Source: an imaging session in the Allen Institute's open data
# In a resting mouse, primary visual cortex surges when the pattern pauses

In this mouse, a blank screen could raise activity in primary visual cortex (V1) more than a moving pattern did. A drifting striped pattern flashed every 0.7 s, and now and then a flash was left out. If the animal was standing still, V1 activity then climbed to more than twice the level that the usual pattern reached. Nearly a quarter of V1 cells took part, and nearly a third at middle depth.

This looks like a cortex reporting a broken prediction. Most of the evidence points to something simpler. Drifting patterns seem to hold a large set of cells down, and those cells spring back in any pause that lasts long enough. The rise is much weaker in the neighbouring visual area, and during running. A pattern of unexpected orientation does something different: it evokes an enlarged response, then a surge as the usual pattern returns, then nearly a second of unusual quiet across V1.

## The circuit and the experiment

V1 is the main cortical target of the visual thalamus. Thalamic input arrives chiefly in its middle layer, and V1 in turn feeds the lateromedial area (LM), the mouse's closest counterpart to a second visual area. Predictive theories hold that such areas compare their input with an expectation and signal the difference. The rival account needs only adaptation and inhibition left over from recent stimuli.

The Allen Institute's OpenScope project imaged both areas at once in an 18-week-old male mouse, for 73 minutes. Neurons carried the calcium indicator jGCaMP8s, confined to cell bodies and expressed without regard to excitatory or inhibitory type. Four depths in each area, from about 50 to 430 µm, yielded 1,264 V1 cells and 928 LM cells. Activity is given as percent change in fluorescence, or as firing estimated from it. The mouse had no task and ran on a disc in bouts, for a little under half the time.

The patterns were full-screen gratings, shown for 0.37 s with 0.33 s of blank screen between them. In the **repetitive series**, one usual grating appeared 2,134 times over 27 minutes. Four odd events interrupted it, 35 times each: a grating turned by 45°, one turned by 90°, a frozen grating and an omission. Before and after came a **mixed series**, in which 14 drift directions, frozen gratings and omissions were equally common. Later the usual grating returned with **irregular gaps**. Faster sequences, a continuous grating, a textured movie and small patches completed the session.

Cells tuned for orientation or direction were commonest at middle depth, 320 to 335 µm, where they made up 81% of V1 cells and 87% of LM cells. In the shallowest planes, where signals were also weaker, they made up only 17% and 9%.

## 1. A pause activates nearly a quarter of V1

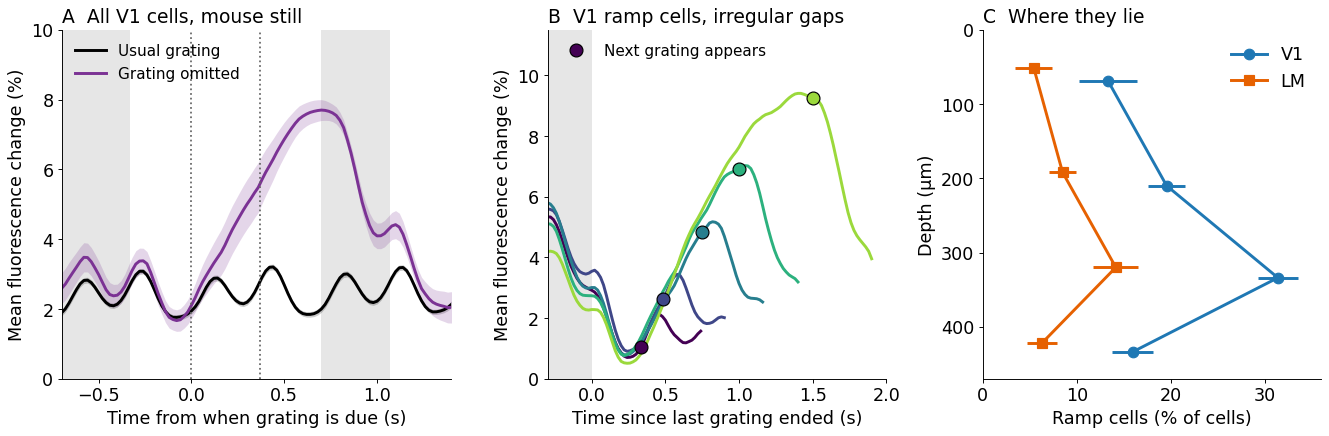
*Grey bands mark gratings, and dotted lines mark the slot of the omitted one. Panel B pools rest and running. Shading and bars are standard errors.*

With the mouse still, the average V1 cell reached 3.2% during the usual grating. After an omission it climbed steadily to 7.7%, peaking just as the next grating arrived. That grating shut the activity off within about 0.3 s. V1 ramped on every one of 21 such omissions. No drifting grating matched this level, although a pause also gives calcium longer to accumulate. A frozen grating came close, at 7.1%. In the first mixed series, however, omissions reached only 3.8%, no more than the best gratings.

Call the cells that rose reliably during omissions ramp cells. They made up 23% of V1 and 9% of LM. From shallow to deep, their share in V1 was 13%, 20%, 31% and 16%. In LM it was 5%, 8%, 14% and 6%. The peak in V1, at 334 µm, is about where the thalamic input layer should lie. But that plane also gave the clearest signals, and among clearly recorded cells the share was about the same at 210 µm. No cell met the same criterion on randomly chosen ordinary trials, and 96% of ramp cells rose again during the omissions of the later mixed series. In V1 their rise was more than four times that of the tissue around them, so it belongs to the cells.

Ramp cells are otherwise ordinary visual neurons. In V1, 69% were tuned and 98% responded repeatably to the movie. Thirty percent had a receptive field that small patches could map. They seem too numerous to be a single interneuron class, and many are probably excitatory.

One possible mechanism is release from inhibition. Large gratings are known to recruit somatostatin interneurons, which suppress the cells around them (Adesnik and colleagues, 2012). In the mixed series, gratings on average suppressed 13% of V1 cells and excited 14%. Yet just 52% of V1 ramp cells answered their best patch more strongly than their best full-screen grating. The ramp also seems to overshoot the resting level. During the closing minutes of small patches, with the screen almost blank and the mouse still, V1 ramp cells idled near 3%, against 9 to 15% after a one-second pause. That suggests a rebound, or a slow response to the grating's end.

## 2. The ramp is timed from the last grating

A prediction error should begin after the expected event has failed to occur. These cells began earlier. Their activity reached its lowest point 0.21 to 0.25 s after a grating ended and then turned upward, about 0.1 s before the next was due. They started the same climb on ordinary trials, where the next grating cut it short.

With irregular gaps, V1 ramp cells followed one common path until a grating interrupted it. They stood at 1.0% after a gap of 0.33 s, 2.6% after 0.48 s, 6.9% after 1 s and 9.3% after 1.5 s. The turning point was nearly the same in all four series, including the first six minutes of the session.

Nor did the ramp need a dependable pattern or rhythm. In the still mouse, the V1 average rose by 5.3 percentage points during an omission in the repetitive series. It rose by 4.7 in the second mixed series and by 4.3 over the same stretch of an irregular gap. These values were not reliably different, though the first mixed series gave only 2.2.

Average activity therefore tracks the time since the last pattern, for about a second and a half, and each new pattern resets it. This agrees with two reports in Science Advances. Nitzan and Buzsáki (2025) found that visual cortical firing ramps straight through an omitted image. A 2026 imaging study found ramps in naive mice and attributed them to relaxation from the preceding stimulus. Here, however, the irregular gaps came after long exposure to the fixed rhythm, so some learned timing cannot be excluded.

## 3. Running weakens the ramp

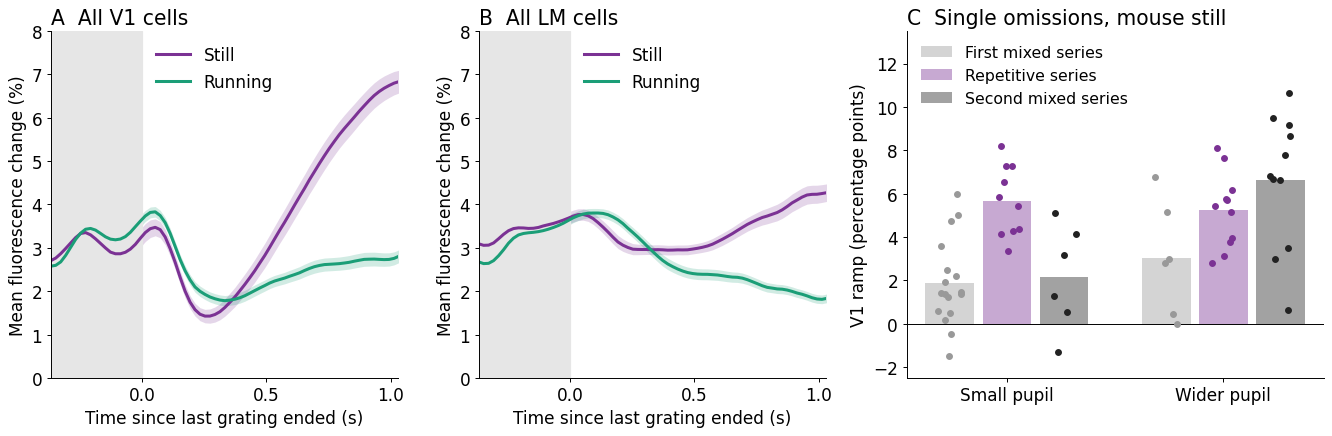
*Panels A and B pool omissions and long gaps from the repetitive series onward. Each dot in C is one omission.*

Running usually strengthens visual responses in mouse V1, and it did so here. Cells that preferred the usual grating fired about twice as much to it during running in the repetitive series. The ramp went the other way. Across all V1 cells it was 4.7 points in 73 pauses with the mouse still, and 0.9 points in 99 pauses with the mouse running. Ramp cells themselves kept a little under half of their rise, while the rest of V1 stopped rising altogether. Running reliably weakened the rise in 47% of V1 ramp cells and strengthened it in 1%. In LM the average changed sign, from a rise of 1.1 points to a fall of 1.3.

Pupil size did not explain this. Within an overlapping range of fairly wide pupils, the V1 ramp was still 5.3 points at rest and 0.9 during running. It also stayed small, at 1.2 points, on running trials without large eye movements. Running dimmed the image by about 1%, too little to hide the ramp.

Running is known to activate somatostatin and parvalbumin interneurons during visual stimulation (Pakan and colleagues, 2016). Sustained inhibition of that kind could restrain the ramp. Alternatively, the resting thalamus and cortex may be more prone to rebound after inhibition. Both are guesses. The effect may not be general, since Nitzan and Buzsáki found similar dynamics at high and low speeds in mice that ran much faster than this one.

One exploratory result goes against a purely passive account. When the mouse was still and its pupil was small, suggesting low arousal, context mattered. The V1 ramp was 5.7 points in the repetitive series and only about 2 in the mixed series (10 and 23 omissions). With a wider pupil it averaged just over 5 in both contexts. An expectation could sustain the ramp at low arousal. Equally, a heavily adapted grating might leave less inhibition behind it.

Arousal may explain part of the ramp's doubling between the first and second mixed series. The pupil was wider in the second, and on small-pupil trials the ramp barely changed. On wider-pupil trials, however, it grew from 3.0 to 6.6 points (6 and 11 omissions), so an effect of experience remains possible.

## 4. Adaptation follows orientation and is deepest at rest

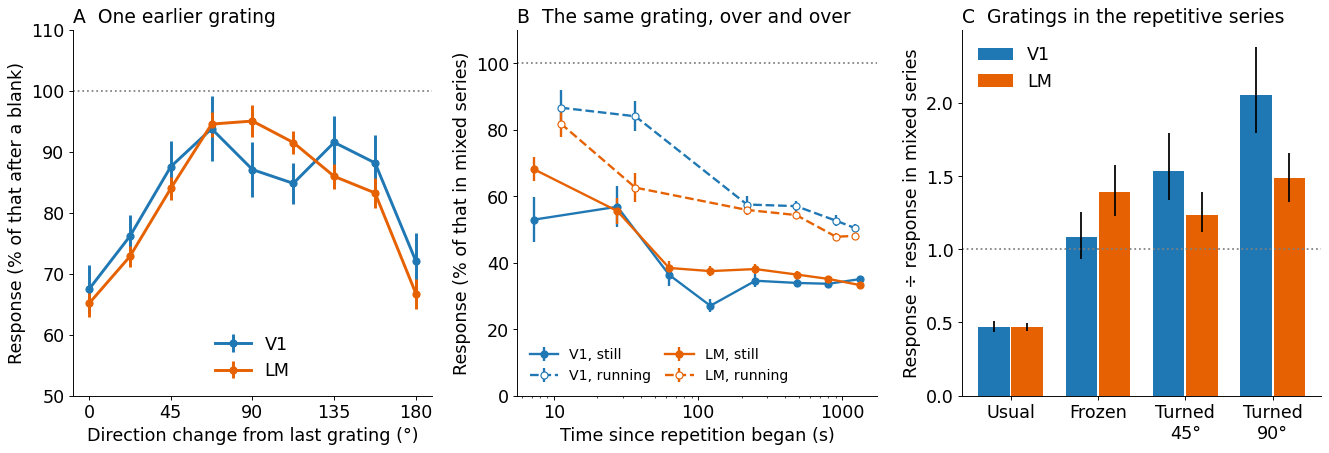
*Each point or bar describes cells that prefer the grating being shown, identified in a separate part of the session. A and B show estimated firing with standard errors. C shows fluorescence responses with 95% intervals.*

A single grating was enough to weaken the next response. In the mixed series, a repeat of the same grating evoked 67% of the firing seen after a blank in V1, and 65% in LM. A preceding grating at right angles left 87% and 95%. A preceding grating with the same stripes moving the opposite way was nearly as effective as an exact repeat, leaving 72% and 67%. The adapting element thus registers orientation and largely ignores direction. Depression of synapses from orientation-tuned cells that respond to both directions would produce this.

Long repetition went further. In the still mouse, firing to the usual grating fell to between a half and two thirds of its mixed-series level within the first 20 s. After about a minute it had settled near 35% in both areas, and the remaining 25 minutes added little. This second step is uncertain: it barely showed in the fluorescence rise to each flash, and the mouse was also settling after a run.

During running, the adapted cells kept just over half of their response, measured against running trials of the mixed series. Locomotion therefore favoured the adapted response more than the fresh one, as extra excitation would if it lifted weakened inputs back above threshold.

Little of the loss lasted. In the second mixed series, firing to the usual grating was back to about 80% of its original level in V1 and 95% in LM. V1 responses to the other directions had grown by 17% on average, so V1 may retain a small trace specific to the repeated grating.

## 5. At rest, a turned grating gains proportionally more in V1 than in LM

Cells preferring the 90° grating responded more strongly when it interrupted the repetitive series than when it appeared in the mixed series. The gain was 2.1-fold in V1 (95% interval 1.8 to 2.4) and 1.5-fold in LM (1.3 to 1.7). For the 45° grating it was 1.5-fold and 1.2-fold. LM responses were about twice as large to begin with, so the 90° turn added a similar amount of fluorescence in both areas. V1's lead was clear only at rest: on nine running trials, the 90° gain was about 1.8-fold in V1 and 1.6-fold in LM.

A hierarchy that amplified errors at each stage would give LM the larger gain. Part of the LM gain may simply reflect recovery from adaptation, because the mixed series often presents similar orientations in close succession. Against mixed-series trials with no similar orientation in the previous two flashes, the LM gain was marginal for 45° and shrank to 1.25-fold for 90°. V1 kept gains of 1.3-fold and 1.7-fold.

The gain did not grow detectably with the length of the preceding run of usual gratings. It was about the same after fewer than three as after 25 or more. This suggests a slowly set state of the circuit. Repetition may weaken the inhibition that the usual grating's cells exert on other orientations, or feedback may favour rare features. Suppressing somatostatin cells is known to reduce such enhancement in V1 (Hamm and Yuste, 2016). The odd gratings were also four times rarer than their mixed-series counterparts, so longer recovery remains a possible contributor.

The frozen grating behaved differently. V1 cells that preferred it gained little from its being odd (1.1-fold), whereas LM cells gained 1.4-fold. V1 ramp cells rose during a frozen grating almost as they did during a blank: by 4.1 against 5.2 points in the second mixed series, compared with 0.2 for the usual drifting grating and about 1 for other directions. Movement of the stripes, more than their contrast, may be what holds these cells down.

## 6. Suppressed cells surge as the usual grating returns

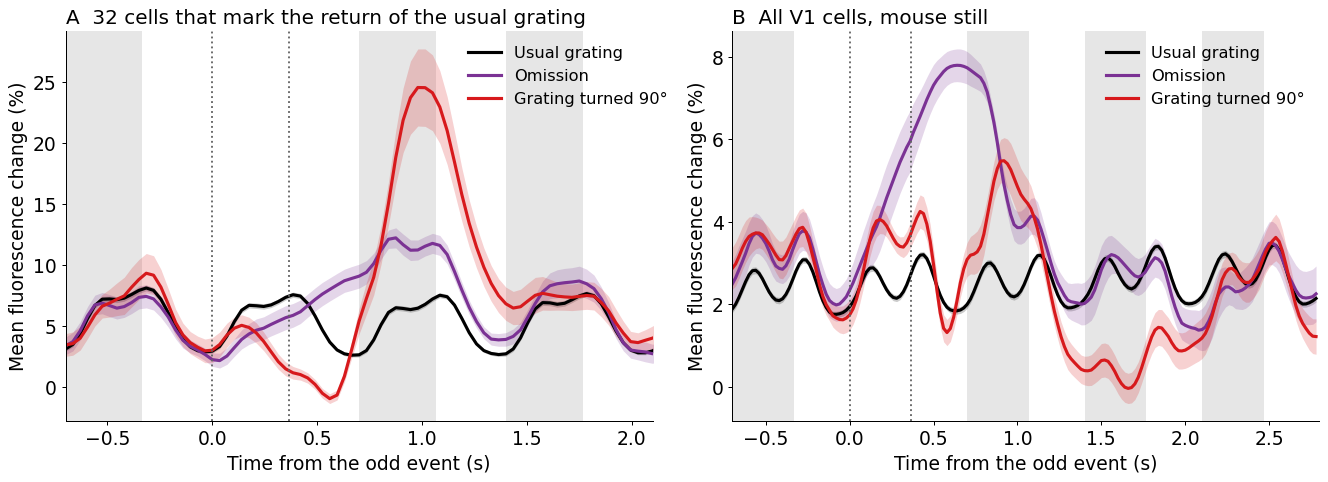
*Dotted lines mark the odd event, and grey bands mark usual gratings. In A, each 90° trial is shown for cells identified from the other trials.*

Thirty-two cells, 18 in V1 and 14 in LM, gave an outsized response one step after the odd event. Chance would yield fewer than one such cell. The 90° grating pushed them below their normal level. When the usual grating came back they averaged 20%, against 7% on an ordinary repeat. They were the extreme of a broader effect: at rest, the V1 average also rose, to 4.5% against 2.7%.

A break from the usual grating does not explain this. An omission gave the 32 cells the same break, yet they then reached only 11%. They reached 12% when that grating appeared in the mixed series. Other cells that preferred the usual grating showed no increase on its return after a 90° turn.

The 32 cells began to rise about 0.1 s before the grating reappeared, which suggests a rebound from inhibition by the crossed orientation. But most of the rise came after it reappeared. And in the mixed series, a crossed or nearly crossed grating followed by the usual one took such cells to only about 14% at rest. The surge thus seems to need the repetitive context, perhaps because a rare grating inhibits more strongly. Like the ramp, it favoured stillness: the cells reached 24% on 23 still trials and 6% on the six running trials.

## 7. Then V1 goes quiet for nearly a second

The second usual grating after an odd one met an unusually quiet cortex. In the still mouse, 1.2 to 1.7 s after a 90° grating began, estimated firing across V1 fell to 38% of normal. It was below normal on 20 of 22 trials. It fell to 58% after a 45° grating and to 63% after a frozen one. LM dropped only to 82–84%. Both ramp cells and cells preferring the usual grating were affected, and V1 had recovered by about 2.3 s. During running the dip was shallow, leaving 77–91%.

Simple fatigue fits poorly. Omissions produced the highest activity of all, yet only a shallow, unreliable dip followed them, to 82%. Pupil size and running did not change reliably after the odd events. Blood flow can darken an image at about this delay and may contribute. But large, abrupt calcium transients, which slight dimming should not erase, also fell to 37% of normal after the 90° grating.

One guess is that a fresh, unadapted stimulus recruits slow inhibition, or briefly disturbs the resting rhythm between thalamus and cortex, in a way that a blank does not.

## What this session adds

In this one animal, much of V1's apparent surprise at a missing stimulus was an after-effect of the previous one. The ramp, the surge on return and the late quiet were all strongest at rest. The ramp and the quiet were also much stronger in V1 than in LM. A shared dependence on inhibition would tie them together, but no interneurons were identified and no inhibition was measured.

Three effects leave room for real sensitivity to context: V1's doubled response to a turned grating, the surge that follows it, and the ramp's persistence at low arousal when one grating repeats. The comparison between areas rests on one patch of each, viewing somewhat different parts of the screen, and needs confirming in other mice.

